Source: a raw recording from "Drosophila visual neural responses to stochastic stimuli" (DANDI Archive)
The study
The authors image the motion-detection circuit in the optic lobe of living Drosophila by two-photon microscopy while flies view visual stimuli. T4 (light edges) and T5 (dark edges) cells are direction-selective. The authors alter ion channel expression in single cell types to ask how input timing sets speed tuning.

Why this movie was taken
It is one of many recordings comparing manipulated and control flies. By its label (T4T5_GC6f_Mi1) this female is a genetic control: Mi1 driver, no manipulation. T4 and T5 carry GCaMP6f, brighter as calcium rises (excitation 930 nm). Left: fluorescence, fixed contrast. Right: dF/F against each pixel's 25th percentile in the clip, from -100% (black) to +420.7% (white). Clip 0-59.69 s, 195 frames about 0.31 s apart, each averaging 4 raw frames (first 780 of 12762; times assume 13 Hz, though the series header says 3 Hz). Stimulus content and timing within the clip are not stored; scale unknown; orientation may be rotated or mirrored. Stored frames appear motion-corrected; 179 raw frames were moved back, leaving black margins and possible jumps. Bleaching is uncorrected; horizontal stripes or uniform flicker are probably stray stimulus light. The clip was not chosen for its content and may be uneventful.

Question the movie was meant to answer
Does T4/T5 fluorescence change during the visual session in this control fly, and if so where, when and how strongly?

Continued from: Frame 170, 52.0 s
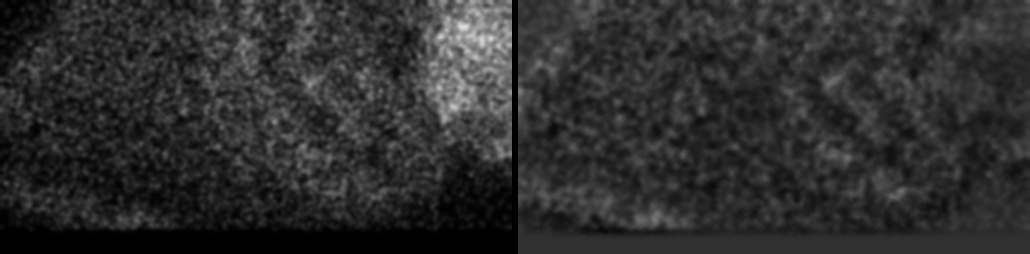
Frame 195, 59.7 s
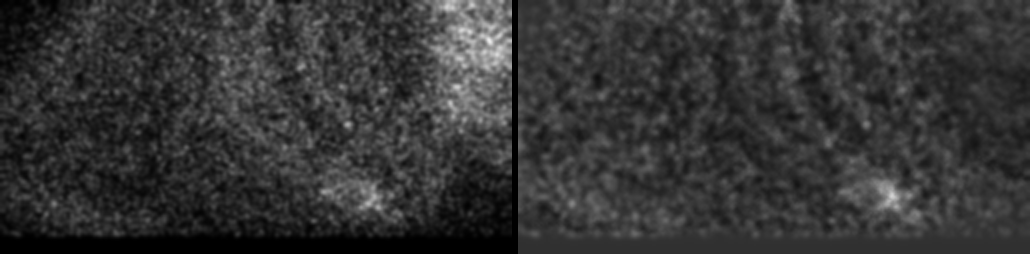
The T4/T5 neurites stay at rest for several seconds, then probably begin a fifth large response at the lower end of the arbor just as the clip ends. The weak streaks of 52.0 s fade by 54.5 s. From about 57.8 to 58.5 s foci at the top of the second band, where the two downward waves entered, rise modestly without travelling, and neighbouring bands sharpen as the brain shifts, so a weak response there cannot be separated from refocusing.

At 59.7 s a compact patch in the lower arbor stands well above baseline, at up to about 325% in dF/F, while the dense tissue keeps its brightness. This resembles the patch at 11.7 s that preceded the first upward wave, so the same columns may be driven again, but no later frame can show whether activity travels. The brain has moved again, leaving refocusing possible.

Light outside the brain has been rising again since about 57 s, as it did before the first upward wave. Each large response has come with such a change, about 12 s apart, so another bright edge is probably arriving, though this is inferred because the stimulus is not recorded.

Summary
T4 and T5 compare signals from neighbouring columns to detect the direction of moving light and dark edges; calcium entry on depolarisation brightens their GCaMP6f. In this control fly, long rests alternated with brief, strong responses in four nested bands, probably the lobula plate layers. An upper-arbor response from 8.6 to about 10.5 s stayed in place in the second and fourth bands. Waves from 11.7 to about 14.8 s and from 23.4 to about 26 s then travelled from the lower toward the upper arbor along the outermost band. Waves from 32.3 to 34.8 s and 44.3 to about 47 s travelled the opposite way along the second band. Each crossed the field in about two seconds, probably as a stimulus drove successive retinotopic columns, and inner bands joined in. Columns already passed dimmed within about a second, as expected of GCaMP6f once drive ends. A mid-arbor patch, by contrast, stayed raised from 15.7 to about 21 s. Near 59.7 s the lower arbor brightened again as the clip ended. Brain movement reshaped the bands throughout, no marker identifies the layers, and all durations depend on the assumed 13 Hz.

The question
Yes for where and when, and partly for how strongly: T4/T5 fluorescence rises strongly, locally and repeatedly. The clearest evidence is the saturated foci at 12.0 to 13.2 s, 24.0 to 24.6 s, 33.8 to 34.2 s and 45.8 to 46.2 s, where dF/F exceeds 420%, more than five times baseline. The 8.9 to 9.8 s foci also saturate and are too bright for refocusing alone. The 16 s and 59.7 s patches are probable responses. Changes before 8 s, at 40.6 s and at 58 s cannot be separated from movement. Stimulus timing is not stored, but stray light outside the brain changes with each wave, rising through its midpoint near 11.4 and 34.5 s and falling near 23.4 and 46.2 s. Two other Mi1 control flies respond near 12, 24 and 34 s, travelling the same way at 12 and 34 s, and also show a patch at 59.7 s, strong in one and weak in the other. Shared visual drive is therefore likely. Saturation hides true peaks, dim baselines and stray light can inflate dF/F, and one clip cannot show any effect of manipulation.

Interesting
1. Opposite waves use neighbouring bands: the outermost at 12 and 24 s, the second at 33 and 45 s, whose centres differ by about one band spacing after movement is removed. Adjacent lobula plate layers are known to prefer opposite directions (PMC5582866). Confidence is high for the separate bands, moderate for layers. Moving edges in known directions, with a layer marker or subtype-specific driver, would test this.

2. Within each direction, one wave comes with rising light and the next with falling light. A bright edge driving T4 and then a dark edge driving T5 could explain this, with both cell types feeding the same layer. Confidence is moderate for edge polarity, low for the cell types. T4-only and T5-only labelling with the stimulus recorded would test this.

3. The mid-arbor patch at 16 to 21 s, and a weaker one in the same place at 40 to 44 s, outlasts GCaMP6f decay and appears only in bright periods. These columns may receive sustained drive, or a well-labelled structure may drift into focus. Confidence is low. Imaging a calcium-insensitive red marker in volumes during a steady bright screen would separate these.

